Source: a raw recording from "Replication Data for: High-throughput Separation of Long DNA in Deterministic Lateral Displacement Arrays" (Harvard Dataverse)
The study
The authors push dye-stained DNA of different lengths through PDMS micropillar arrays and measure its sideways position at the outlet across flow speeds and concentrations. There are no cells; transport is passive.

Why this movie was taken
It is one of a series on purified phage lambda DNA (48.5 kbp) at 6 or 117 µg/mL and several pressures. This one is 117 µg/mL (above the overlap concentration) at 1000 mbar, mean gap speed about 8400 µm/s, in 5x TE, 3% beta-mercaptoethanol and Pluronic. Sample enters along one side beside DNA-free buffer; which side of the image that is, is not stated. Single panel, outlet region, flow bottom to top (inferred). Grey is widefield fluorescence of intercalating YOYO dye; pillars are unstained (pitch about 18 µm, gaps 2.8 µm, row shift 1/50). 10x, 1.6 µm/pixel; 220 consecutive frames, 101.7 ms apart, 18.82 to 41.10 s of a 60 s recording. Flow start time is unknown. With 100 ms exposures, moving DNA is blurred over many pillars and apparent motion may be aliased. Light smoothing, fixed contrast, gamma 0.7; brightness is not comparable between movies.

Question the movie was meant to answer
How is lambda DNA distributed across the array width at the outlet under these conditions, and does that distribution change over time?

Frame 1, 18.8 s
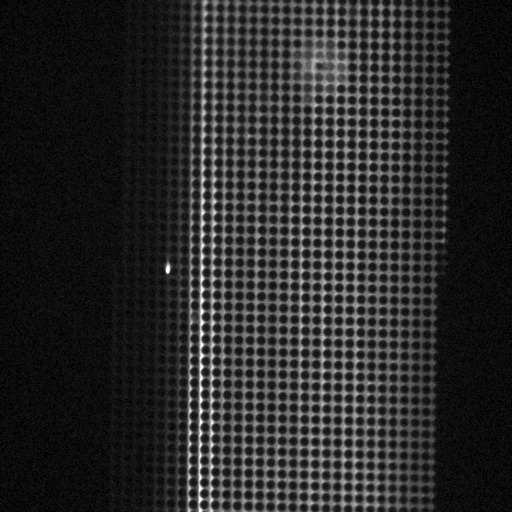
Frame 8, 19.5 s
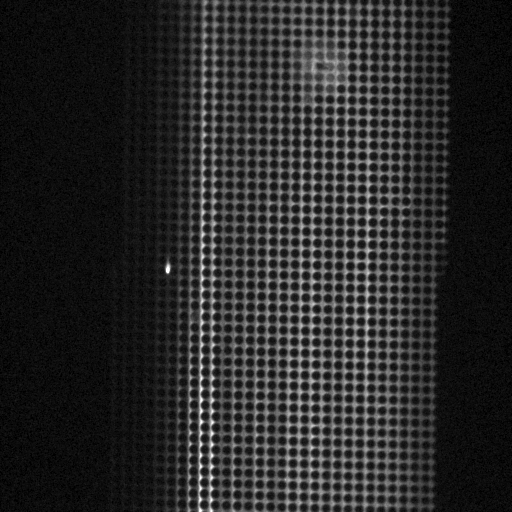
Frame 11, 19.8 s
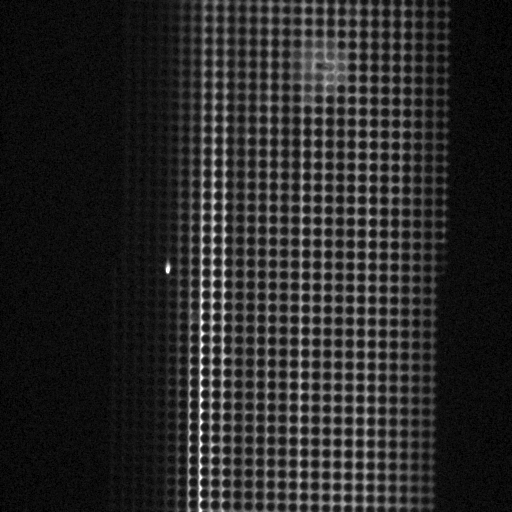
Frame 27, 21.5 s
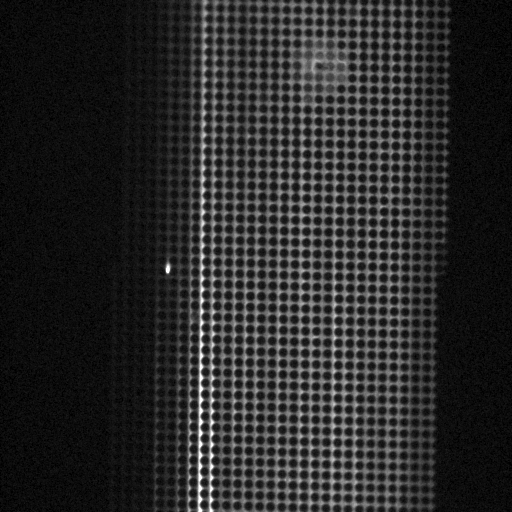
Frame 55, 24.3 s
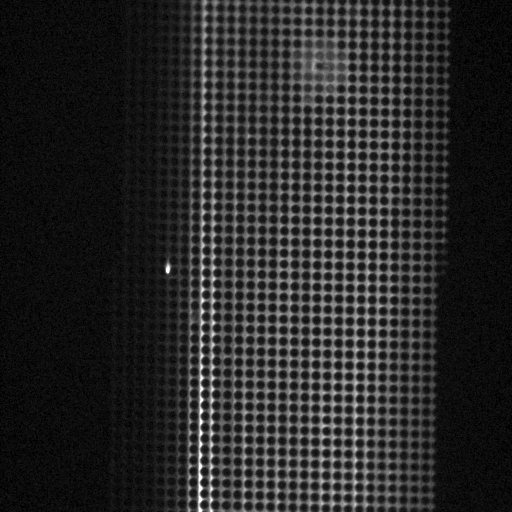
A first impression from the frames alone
Two transport modes may coexist: edge DNA follows its lane while part of the plateau DNA steps one lane away from the flank. Seen or measured, according to the notes: fluctuations in edge lanes leave in the lane where they entered, whereas a sizeable part of plateau fluctuations leaves one lane further from the flank. The field spans roughly one 50-row period. Established: in DLD arrays, displaced particles follow the pillar columns, while undisplaced ones zigzag one lane per period. Inference: one nominally monodisperse DNA sample may be split between modes at the same speed, for example because conformation, entanglement or local concentration changes its effective size. Individual packets followed by eye mostly keep to their lanes, so the shift is only statistical so far.

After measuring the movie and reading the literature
Fast DNA partly slips one lane sideways
In one movie of fast-flowing DNA in a forest of tiny pillars, part of the DNA keeps to its lane and part slips one lane over, and slipping is rarer near the stream's leading edge.

The array offers DNA two routes. Molecules held off by the pillars follow the tilted columns; those that go with the mean flow cross one column per 50 rows. The first reader suspected that both happen here and that the enriched edge differs from the plateau. In this movie the pixels agree. The cause is untested.

I followed brightness fluctuations lane by lane over 39 rows. They arrive 2-3 frames later, as expected: 8400 um/s in the gaps averages to about 3 mm/s over the open space (my arithmetic), or 0.23 s. The share stepping one lane right is 0.12 on the left shoulder, 0.06 just inside the peak, then 0.22, 0.35 and 0.45 across the plateau. The difference between the rightmost group and the inner edge is 0.40 [0.28, 0.52] and survives every processing choice tried. No positive leftward shift appears. A wholly undisplaced stream should show about 0.78, so the plateau is intermediate. Clipping is confined to the peak, and unclipped lanes beside it also mostly keep their lane.

Several results cut against a tidy story. Single lanes scatter (0.17 to 0.66 within the right half). The section furthest downstream shows little gradient within the plateau. Lanes 14-15 are not free of stepping (z = 3.5). Lanes 26-30 carry an unphysical negative leftward weight. The routes do not share a speed: stepped material arrives about one frame late.

Other movies limit the claim. Stepping was found in 2 of 5. Dilute DNA at 100 mbar steps at least as much (0.30 over 17 rows and 0.53 over 35, against 0.18 and 0.30 here), so high concentration is not required. That movie shows no gradient: its halves give 0.53 and 0.54. At 50 mbar, dilute, a share of 0.3 would have been detected and was not; 0.15 could have been missed. The 20 mbar movie is inconclusive and the 10 mbar movie untestable. A rise with speed is therefore suggested by one dilute pair only.

The simplest account is incomplete displacement, which the paper describes through outlet distributions and zigzag motion. Prior sorting of the stream may explain the gradient, but so may shorter fragments or a crossing rate that varies with local conditions. Blurred bulk fluorescence over less than one period cannot choose, and it weighs fluctuations rather than mass. Intermediate and mixed modes are known for particles. What remains new is a lane-resolved crossing share and its gradient, seen in one of the two movies with stepping.

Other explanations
1. Projection or processing artefact (clipping, lane drift, blur, excerpting, gamma). Unclipped lanes on both sides of the peak behave alike; the shift is one-sided, delayed and grows with distance; same-strip neighbour correlation is only 0.04-0.07; the result survives changes in processing. Exposures of 100 ms blur packets along lanes, not across them. Widefield light is summed over depth, so slow DNA at floor and ceiling is mixed in; that could bias the share. The weights count fluctuations, not mass. As the whole cause: under 5%.

2. One population crossing at a rate set by local conditions (concentration, viscosity, position in the gap). Less than one period is visible, so this is not separable. About 35%.

3. Shorter fragments that always zigzag and stay on the inlet side. The paper mentions 'a considerable portion of shorter fragments' in an original sample; Figure S3's title indicates T4. Untested for lambda. About 35% as a contributor.

4. High concentration or entanglement as a necessary cause. Against: dilute DNA at 100 mbar steps as much or more (0.30 vs 0.18 over 17 rows, plateau lanes only in the main movie; 0.53 vs 0.30 over 35). Dense packets step slightly less than sparse ones (0.23/0.31, 0.33/0.47, 0.47/0.59; errors nearly overlap), which leaves a weak modulating role open. As a necessary cause: under 10%.

5. Ordinary streamline dispersion near pillars. It can explain the late arrival and is part of zigzag motion.

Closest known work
Nearest: PMC9611613 (opened; source). Same: same data, partial displacement declining with speed, zigzag against displacement. Differs: time-averaged outlet distributions only. What is left as new is a lane-resolved crossing share and its gradient in one movie.

PMC7770818 (opened, passages; DLD review). Same: bump, altered zigzag and zigzag modes; reduced displacement at high particle concentration; its reference list has two 2011 'mixed motion' papers by Kulrattanarak et al. (not opened). Differs: nothing in the passages read measures crossing shares across a DNA stream.

PMC10603618 and PMC10893274 (opened, passages; same group). Viscoelastic waves of DNA in pillar arrays; no DLD lane-crossing analysis in the passages read.

PMC7559514 (not opened; abstract only). Advection-diffusion model of DLD transport.

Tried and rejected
Log-intensity correlation alone showed the same pattern but not shares. The -1 share as a ratio is meaningless where weights are negative, so weights are quoted. The claim that slow movies lack stepping was cut back after an injection test: at 50 mbar an injected 0.30 gives a correlation of 0.093 against a null SD of 0.029, detectable, but 0.15 gives 0.043, not detectable; at 20 mbar even 0.30 gives 0.052 against 0.038, so that movie is inconclusive. These injections kept their delay fixed. The 10 mbar movie loses lane correlation (0.09 by 17 rows). Lane-resolved regression in the dilute movie was too noisy (39-row shares 0.80, 0.42, 0.37, 0.70). Flux balance from mean profiles was abandoned for uneven illumination.

